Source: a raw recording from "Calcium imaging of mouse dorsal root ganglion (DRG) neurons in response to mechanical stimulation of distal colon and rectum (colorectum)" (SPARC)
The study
The authors keep DRGs connected ex vivo to the mouse distal colon and rectum, apply mechanical and chemical stimuli to the gut, and map which ganglion neurons respond.

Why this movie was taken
It is one of many recordings in a systematic survey, not chosen for what it shows. It films the T12 ganglion of mouse 20200923 (saline group; sex and age not given). VGLUT2 sensory neurons express GCaMP6f (brighter when calcium rises); widefield. The file name indicates graded colorectal distension (steps from 15 to 60 mmHg); onset times are not recorded. 'Lyr2' is not explained. Left: fluorescence as deposited, reduced in size. Right: the same field, aligned, showing each spot's rise over baseline relative to its surroundings (black none, white 5%), lightly smoothed. The right panel hides field-wide changes; focus shifts, movement or debris can light it up, and rings or crescents when the tissue shifts are probably dust. One frame in 7 of 1225 was kept (175 frames), so brief events can be missed. No time stamps or reliable scale; complete recordings of this series last about 30 to 35 s. Only a small share of a ganglion's neurons serve the colon.

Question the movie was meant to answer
Do any neurons in this ganglion change their calcium signal during colorectal distension, and if so which, where and when?

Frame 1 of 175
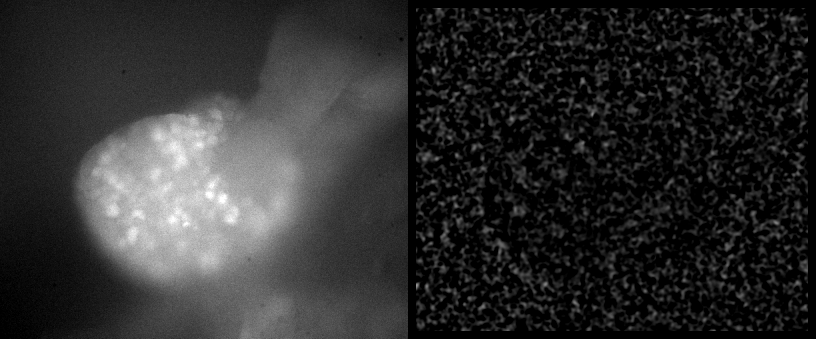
The T12 ganglion holds the cell bodies of spinal sensory neurons, whose axons run out to peripheral targets and in to the spinal cord. Those that serve the colorectum detect stretch at endings in the gut wall. When distension opens mechanosensitive channels there, action potentials travel to the ganglion and can invade the soma, where voltage-gated channels let calcium in. GCaMP6f then brightens quickly and fades more slowly, so it reports spiking indirectly, and a single spike may pass unseen. Graded pressure should recruit low-threshold afferents first and high-threshold, probably nociceptive, ones later. Because few neurons in any ganglion supply the colon, a real response would be one or a few bright somata among many silent ones.

At the start the ganglion appears to be at rest. Many rounded somata glow within the oval ganglion, clustered mainly on the side away from the paler tissue that is probably nerve or root. Their steady brightness reflects GCaMP6f expression, resting calcium and depth of focus, so a bright cell is not necessarily an active one; the diffuse glow comes from cells out of focus. The rise-over-baseline map holds only fine speckle inside and outside the ganglion, with no soma-sized signal, so no neuron is detectably responding yet.

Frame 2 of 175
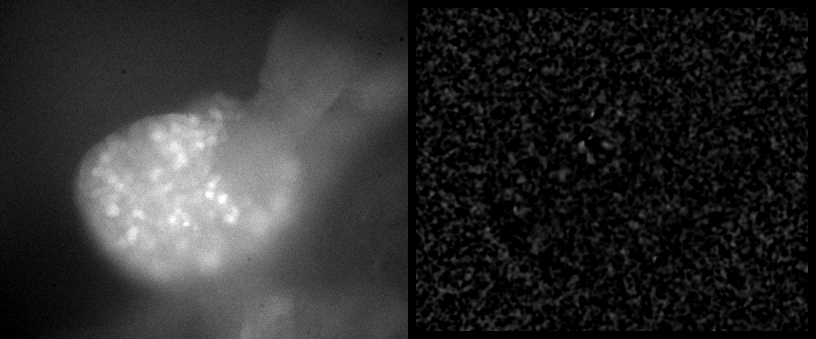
The ganglion's neurons still appear to be at rest: no soma brightens in the fluorescence view, and no rounded, cell-sized rise stands clear of the background. The only local difference is a few faint flecks among the crowded somata along the ganglion's upper margin, near the side where the paler tissue joins. They are smaller than most cell bodies, irregular, and set beside dark patches. That pairing is more likely where bright cell edges have moved slightly than where calcium has entered a neuron, since a spiking soma should fill in as a whole and then fade over several frames.

A weak, early calcium rise in one of these cells cannot be ruled out from a single frame; it would have to persist and grow in the same soma. For now, there is no sign that colorectal afferents have been recruited, either because distension has not begun or because its pressure is below their threshold.

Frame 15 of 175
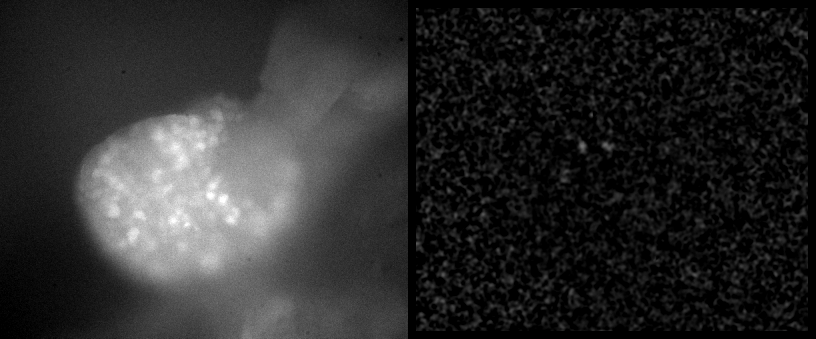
The gut is probably distended for the first time in this interval. About 1.5 s into the recording, if it lasts 35 s, the whole ganglion jumps slightly against fixed dust specks within about one frame and stays displaced. Two other recordings of this ganglion jump at the same frame, so a timed stimulus tugging the attached nerve explains it better than bath drift. The pressure was not recorded; this group's published protocol starts at 15 mmHg (PMC6513768).

No neuron answers the jump. Two small spots among the crowded upper somata hold a weak rise over baseline, about 1 to 1.5%, but it was there before the ganglion moved and does not step up with it. Low ongoing firing could sustain such a level, and so could a small, lasting displacement of bright cell edges. An afferent recruited at this pressure should brighten quickly in one soma after the jump, and none does. Colonic neurons here may have higher thresholds, or lie out of focus.

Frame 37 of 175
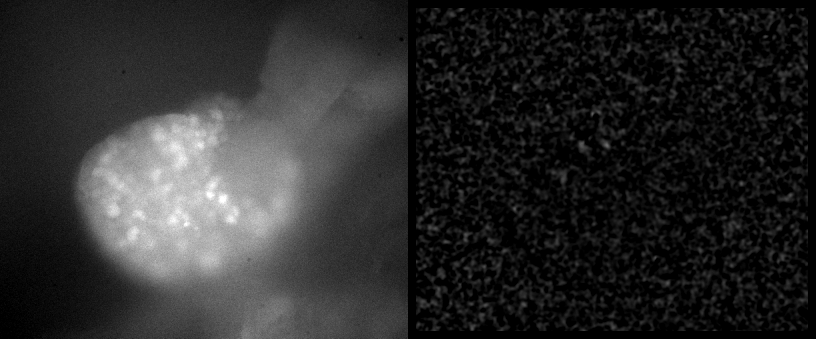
The ganglion's neurons stay quiet through what was probably the whole first distension and its release. The tissue holds its small displacement for most of the interval, about 5 s in all since the jump, then slips back within a frame or two about 1 s before the end. It does so at the same frames in two other recordings of this ganglion. That hold matches the 5 s pressure steps this group has described (PMC6513768).

The two candidate spots among the upper somata neither climb, decay nor drop when the ganglion returns. A fainter third patch, slightly deeper, stays near 1% and varies only by the flicker between neighbouring frames. A slowly adapting afferent should have held raised calcium during the step and lost it afterwards, so these patches do not encode the stretch. Their flat course also weakens slow clearance after earlier activity, leaving low tonic firing or bright cell edges lying slightly off their average place. Any colonic neurons in focus here were not recruited visibly by the lowest pressure.

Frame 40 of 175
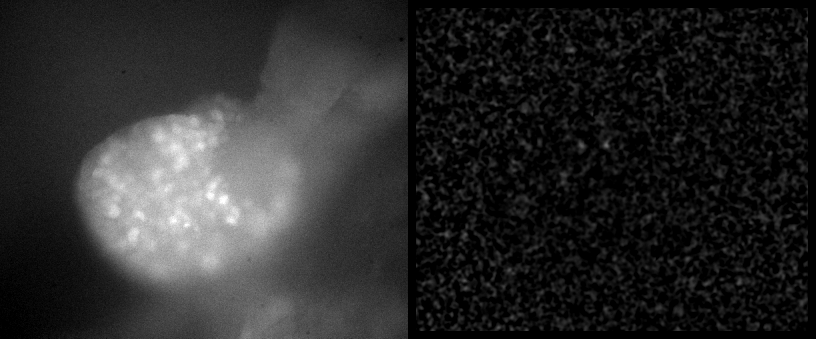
A second distension probably begins in the last frame of this short interval. After more than a second at rest, the ganglion jumps again against the fixed dust, in much the same direction as before. Two other recordings of this ganglion jump at the same frame, as a timed pressure step pulling on the nerve would produce.

No neuron has responded yet, and none could be expected to have done so visibly: mechanical filling, spike conduction and GCaMP6f brightening together need a fraction of a second, about the spacing of these frames. The two upper candidate spots keep their weak signal and the deeper third patch pales slightly, both within frame-to-frame flicker. They show no change at the jump, so they are still no evidence of recruitment. A neuron silent at the first pressure but firing at this one would be a candidate for a higher threshold.

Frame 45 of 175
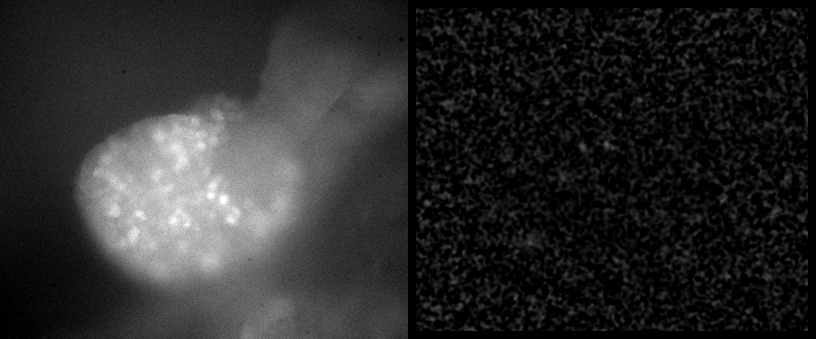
A neuron near the ganglion's lower margin, on the side away from the paler tissue, may have just fired in answer to the second distension. A diffuse patch about as wide as a soma, or slightly wider, emerges beside a bright cell cluster about 0.4 s after the ganglion jumped. It reaches roughly 1.2% above baseline within about half a second and is slightly weaker by the end. It rises as a whole, unlike the two flat upper candidates, which fits a few spikes bringing calcium into one soma; the soft outline suggests a cell below focus.

The close timing invites two readings. A colonic afferent may have been recruited by the higher pressure, having shown nothing clear at the first step. Or the same tug on the nerve may have brought a nearby bright edge into focus. No similar patch appears here at this moment in two other recordings of this ganglion, but those were probably focused at other depths. One event cannot exclude spontaneous firing either.

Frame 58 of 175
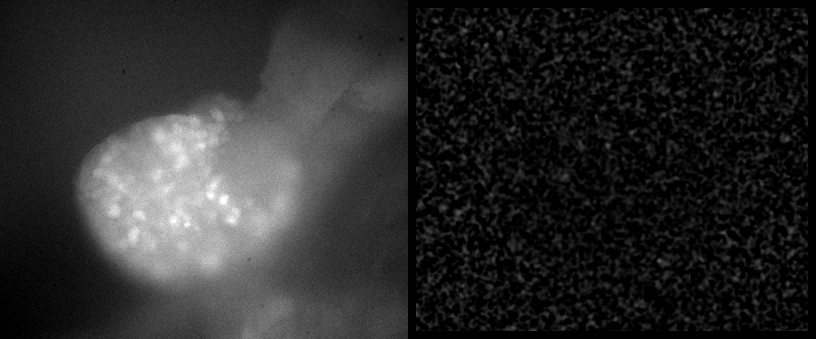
The neuron near the lower margin probably completes a small calcium transient here. Its patch brightens again to a peak about 0.4 s into the interval, then weakens and is almost lost about a second later. The slight weakening I noted last time was therefore not the start of its decline. A local rise lasting about 2 s fits a few spikes, with calcium then cleared from the soma.

The ganglion stays displaced throughout, so the presumed distension is still being held while this cell goes quiet. That weakens the focus explanation, since a refocused edge should stay bright as long as the tissue stays put. It leaves a brief response near the onset of the step, as a rapidly adapting afferent would give, or spontaneous firing. Splanchnic muscular afferents adapt faster than pelvic ones (PMC6288476), so a phasic response would not be surprising in a thoracic ganglion.

The deeper third patch and the two upper candidates strengthen together for a few frames and sink together. Such shared flicker fits slight tissue movement better than separate firing.

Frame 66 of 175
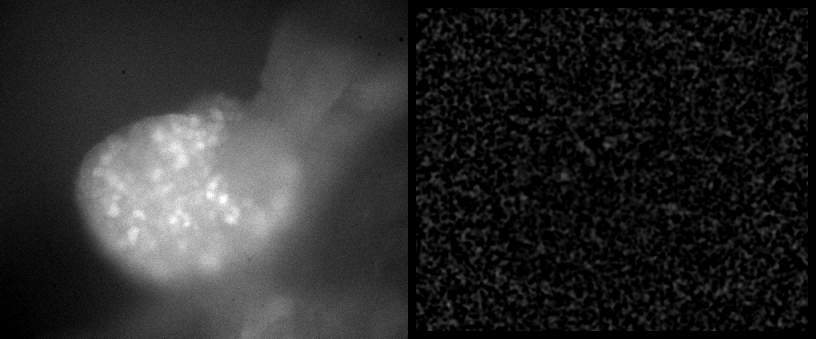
The second distension probably ends here: about a second into the interval the ganglion slips back against the fixed dust, some 5 s after it moved. Two other recordings of this ganglion return at the same frame. The lower-margin neuron does not fire again, so if it answered this step, it did so only near the onset.

The deeper third patch, in the middle of the ganglion, looks compact and clear for a few frames before the return, then fades toward its usual faint level. One or a few spikes could do this, but the patch has held about 1% since the start, and this peak exceeds that by only about 0.4%, close to its ordinary flicker. The upper candidates do not rise with it this time, which leaves brief firing possible but unproven. No soma is clearly driven by the held pressure or by its release.

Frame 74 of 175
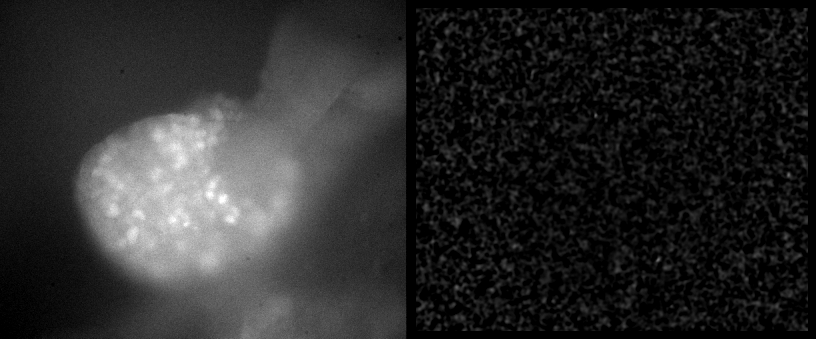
A third distension probably begins at the very end of this interval. The ganglion rests for about 1.5 s, then jumps against the dust and image border two frames before the end, at the same frame as in two other recordings of this ganglion. The jump is larger than the earlier ones, as expected if a higher pressure pulls harder on the attached nerve. The sharp points that appear, some beyond the ganglion, are that dust, not spiking neurons.

No neuron shows a new calcium rise. The middle patch and one of the two upper candidates sink toward the speckle together, while the other upper one weakens less. A shared loss around a tissue jump, with no step up at earlier pressures, makes a small displacement or refocusing of bright cell edges the better explanation for all three, and tonic firing less likely. Clearance after spikes in the middle cell would not explain why its upper neighbour fades too. Any response to the new step would need at least another frame or two to show.

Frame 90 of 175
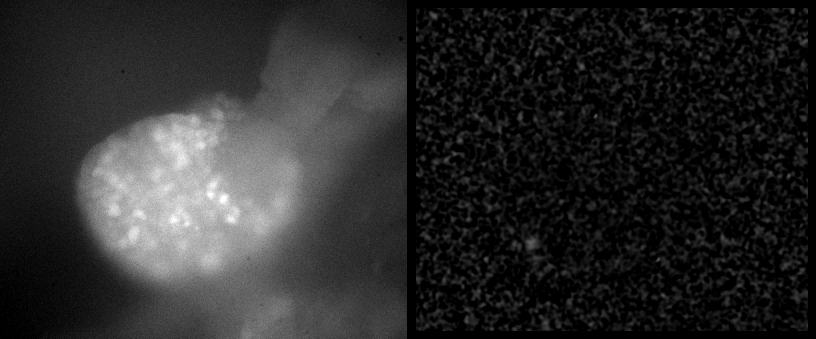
A neuron near the lower margin, on the side away from the paler tissue, probably starts a new calcium rise late in what is probably the third distension. The ganglion holds its displacement through these roughly 3 s, and most neurons are quiet. Then, nearly 3 s after the jump, a compact, soma-sized spot emerges from the speckle within about half a second. It is in the same place as the earlier transient, so it is probably the same cell.

The rise starts while the tissue is being held still, so the jump itself cannot have produced it. Spikes admitting calcium into one soma fit better than refocusing, although the signal is only about 1.5% above baseline. A colonic afferent that needs sustained stretch, or one excited by a contraction against the filled gut, could fire this late; a spontaneous firer could too. A second faint patch farther along the lower margin brightened soon after the jump and wavers during the hold, so it more likely follows tissue position.

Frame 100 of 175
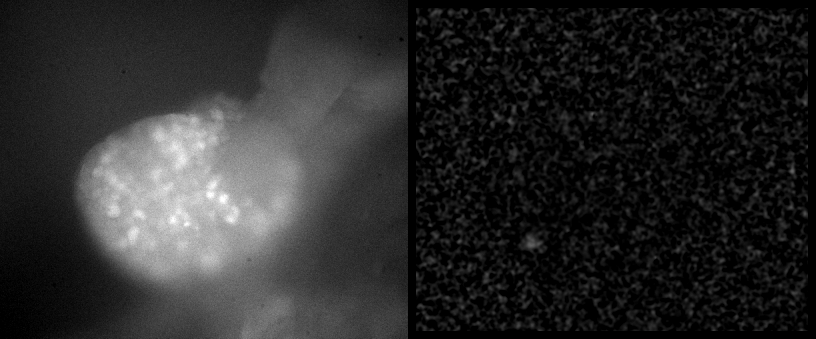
The neuron near the lower margin probably fires a stronger burst here. Its soma-sized rise climbs for about the first second to roughly 2 to 3% above its surroundings, then weakens slowly without disappearing. A climb over more than a second suggests repeated spikes adding calcium faster than the soma clears it. This is the clearest single-cell signal so far, confined to one patch and absent from the same place in two other recordings of this ganglion, which were probably focused elsewhere.

The ganglion slips back at about 1.5 s into the interval, so the third distension probably ends then. The cell peaks shortly before this release and starts to fade around it, as expected of an afferent losing its stretch, but also of a burst that happened to end. The signal survives the return of the tissue, so it is not simply an edge held in a shifted position. The second patch farther along the lower margin vanishes with the return, which marks it as movement rather than firing. Recruitment, if this is recruitment, is sparse.

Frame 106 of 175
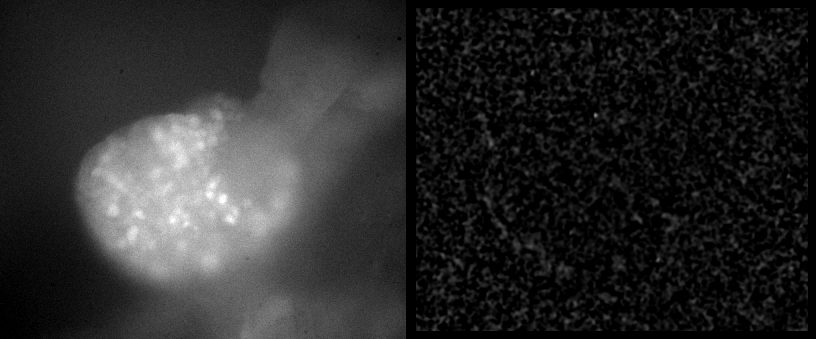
The neuron near the lower margin probably ends its burst while the ganglion is at rest. Its soma-sized rise weakens steadily and is almost lost about 0.9 s into the interval. GCaMP6f dimming in this way fits a soma clearing calcium once spikes no longer replace it. The whole episode lasted about 3 s and outlived the presumed third distension by about a second, so most of the firing probably fell within the step and the rest is clearance or a few late spikes.

In the last two frames the ganglion jumps again, farther than before, and a thin line of apparent rise traces its outer margin past this cell. Two other recordings of this ganglion jump at the same frame, so a fourth and stronger distension has probably begun. A firing soma would fill as a round patch, so the line is the tissue edge shifting under tension, not neuronal activity. No other neuron responds yet.

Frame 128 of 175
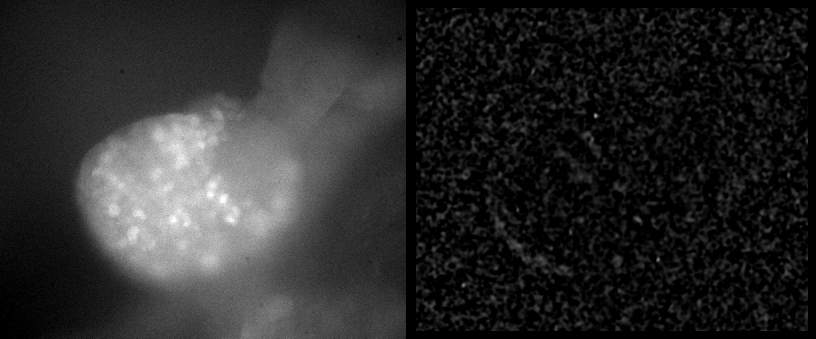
The ganglion is probably held under the strongest distension for this whole interval, about 4 s. It stays displaced roughly twice as far as at the first step, and its lower outer margin lights up as a curved line that broadens over the last second or so. The same margin signal appears at the same frames in two other recordings of this ganglion, so it is tissue edge pulled with the gut, not calcium.

The lower-margin neuron may fire once more: its patch rebrightens for about half a second soon after the jump, then is lost, although the moving edge runs through it. Its rise during the third step began without any jump, so that one stands. A second patch farther along the margin stays bright throughout, as at earlier displacements, and is probably movement. Faint streaks among the upper somata near the end have the same likely cause.

One upper soma, near the early candidates, starts a very small rise in the last second. It is too weak to separate from these streaks. No neuron fires steadily through the strongest stretch, so sustained high-threshold recruitment is not evident here.

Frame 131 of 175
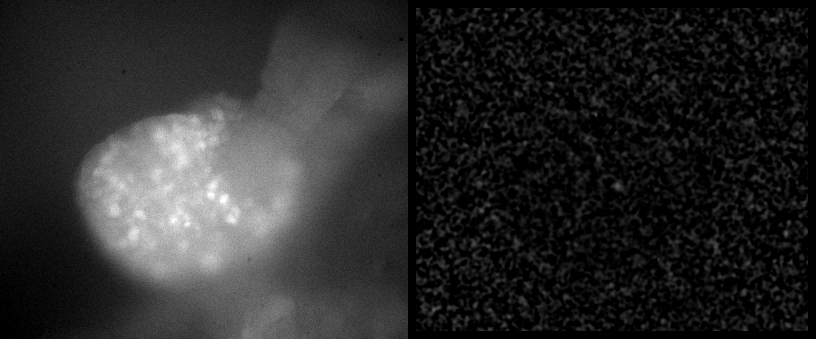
The fourth distension probably ends here, and the ganglion snaps most of the way back within about two frames. The apparent rise along its lower outer margin thins and is almost lost, the streaks among the upper somata fade, and the second lower-margin patch disappears with them. Two other recordings of this ganglion return at the same frame, which points to release of gut pressure rather than settling of the bath. Loss of all these signals together confirms that they reported tissue position and not firing.

One small spot on the bright somata in the middle of the ganglion becomes clearer as the tissue returns, from about 0.8 to 1.2%. It had been creeping up during the strongest step, and a bright cell that gains at a sudden return is probably being refocused, although a few spikes on release cannot be excluded. The upper soma that began to rise before the release keeps its faint signal. No neuron shows the sharp loss of calcium expected if it had been firing throughout the step.

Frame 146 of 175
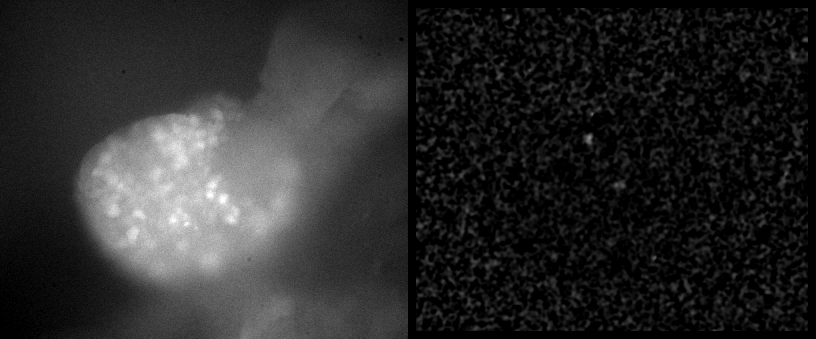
A neuron among the crowded upper somata probably accumulates calcium after distension has ended. Its spot climbs through these 3 s, from less than 1% to almost 2% on the rise map, and becomes compact and nearly soma-sized. It lies close to the two early candidates, but both of those stay dark, so this is a different cell. The climb began faintly just before the strongest step was released and continues without it, so held pressure cannot be what sustains it.

Repeated spikes adding calcium faster than the soma clears it could produce such a ramp, as in an after-discharge or firing driven by gut contraction. So could slow refocusing: the ganglion is still creeping back toward rest over these seconds. No other soma climbs comparably, which favours the cell. In this group's preparation GCaMP6f can show single spikes as separate transients up to about 4 per second (PMC6513768), and none is visible on this ramp. The bright middle soma keeps its small rise without growing.

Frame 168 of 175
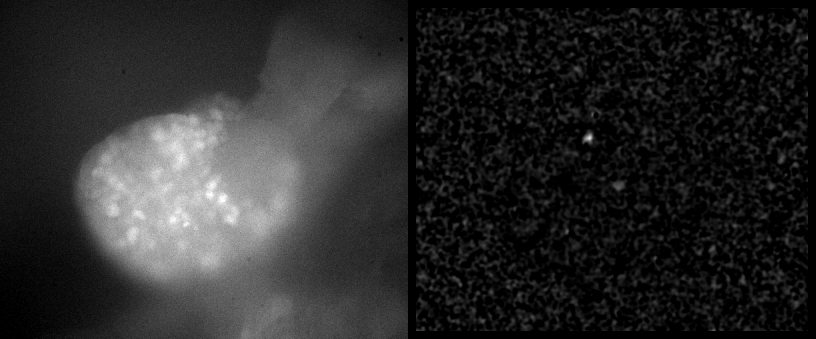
The upper neuron probably keeps accumulating calcium, with no distension under way. Its compact spot brightens for about the first 3 s, to almost 3% on the rise map and 5 to 6% above the surrounding tissue in fluorescence, then begins to level off and ease. This is the strongest and longest local rise of the movie, far beyond what comparable spots in the ganglion show.

The ganglion has probably rested since the strongest step ended, so this cell is not a slowly adapting afferent following maintained stretch. The smooth climb takes about 7 to 8 s, much slower than the sub-second rise expected from a burst. After-discharge, a slow calcium load, or spontaneous activity are possible. A different soma in another recording of this ganglion climbs at the same phase, which suggests a delayed effect of the stimulus series, either on neurons or on local focus.

The tissue stops creeping about 1 s into the interval while the spot still brightens, which weakens the focus explanation for it. The bright middle soma strengthens slightly but lies among the brightest cells, so it remains unproven.

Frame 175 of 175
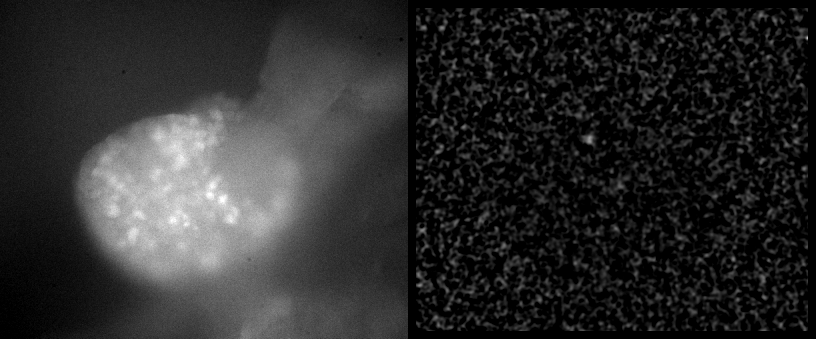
The upper neuron stays well above its starting level to the end of the recording, but its calcium is now slowly falling. Its compact spot has lost perhaps a fifth of its peak by the last second, before the speckle strengthens in the last frame. A slow decline after a climb of several seconds fits firing that is waning, or calcium entry that clearance is beginning to outpace. The ganglion remains at rest, so no further distension is driving it. The bright middle soma keeps its weak patch until just before the end and pales in the noisier last frame; it remains unproven.

The tiny crescent beside a dark spot just above the upper neuron is a dust speck: it sits at the same place in other recordings of this ganglion. It reports where the tissue lies relative to the optics and says nothing against this cell.

Overall, the upper neuron has the largest rise, but most of it falls after the last step. The lower-margin neuron is smaller and intermittent, yet it is the better candidate for a response during distension.

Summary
Colorectal afferents have some of their somata in this ganglion. Distension opens mechanosensitive channels at their gut endings, and spikes reaching the soma admit calcium, which brightens GCaMP6f. Times assume a recording of about 35 s.

The ganglion itself probably reveals the stimulus. It is displaced four times for about 5 s each, with rests of about 1.5 s, and about twice as far in the last step as in the first: frames 8–31, 40–64, 73–97 and 105–130. Two other recordings of this ganglion move at the same frames, and an S1 ganglion from another mouse shows dust signals in matching windows. The pattern fits the 15, 30, 45 and 60 mmHg, 5 s steps this group has described (PMC6513768).

Most neurons showed no detectable calcium change. A lower-margin neuron probably fired briefly just after the second step began (about 8–10 s) and more strongly late in the third (about 17–21 s). An upper neuron began a faint rise late in the fourth step (about 24–25 s), climbed smoothly after release to a peak at about 32 s, and then slowly declined. Three weak early patches, a bright middle soma and the lower margin are probably tissue position or focus.

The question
The movie answers this partly. The lower-margin neuron is the best candidate for a response during distension. It is quiet in the first step, rises about 0.4 s after the second begins (frames 42–52), rises again nearly 3 s into the third (frames 88–105, peak 95), and perhaps rises briefly at the start of the fourth (frames 108–111), where a moving edge blurs the reading. Its third-step rise begins while the tissue is held still, so movement does not explain it. Its timing within the steps is inconsistent and does not grow with pressure. The steps fill much of the first 26 s, so spontaneous firing remains possible.

The upper neuron has the largest rise, 5 to 6% above its surroundings. It emerges at about frame 122, peaks near 162 and is still raised in frame 175. Most of it falls after the last release, so it does not track held pressure. The middle patch (frames 58–66) and bright middle soma (frames 131–175) are unproven. The margin signal in frames 105–130 and the second lower-margin patch are movement. Step times are inferred from tissue movement, not from a pressure record. Quiet neurons are not proven unresponsive, since brief, deep or field-wide signals could be missed.

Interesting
1. The lower-margin neuron rises in the second and third steps and not clearly in the first. It could be a higher-threshold splanchnic afferent, a class common in this pathway (PMC6288476), or a spontaneous firer. Confidence is low to moderate. Repeated and shuffled steps with a pressure record, then block of gut-nerve conduction, would separate these.

2. The upper neuron climbs over 7 to 8 s, mostly after distension has ended, without visible single transients. Another soma does much the same at the same phase in a second recording of this ganglion. This could be after-discharge, a slow calcium load or delayed local refocusing. That the rise is real is fairly certain; that it is firing is not. Soma recording and a calcium-insensitive reference fluorophore would decide.

3. The gut probably tugs the ganglion through its nerve with every step, so movement artefacts are locked to the stimulus and can imitate pressure coding. The second lower-margin patch does exactly this. Confidence is high for the movement and moderate for the cause. Distending with nerve conduction blocked, and tugging the nerve without distension, would show how much signal is mechanical.

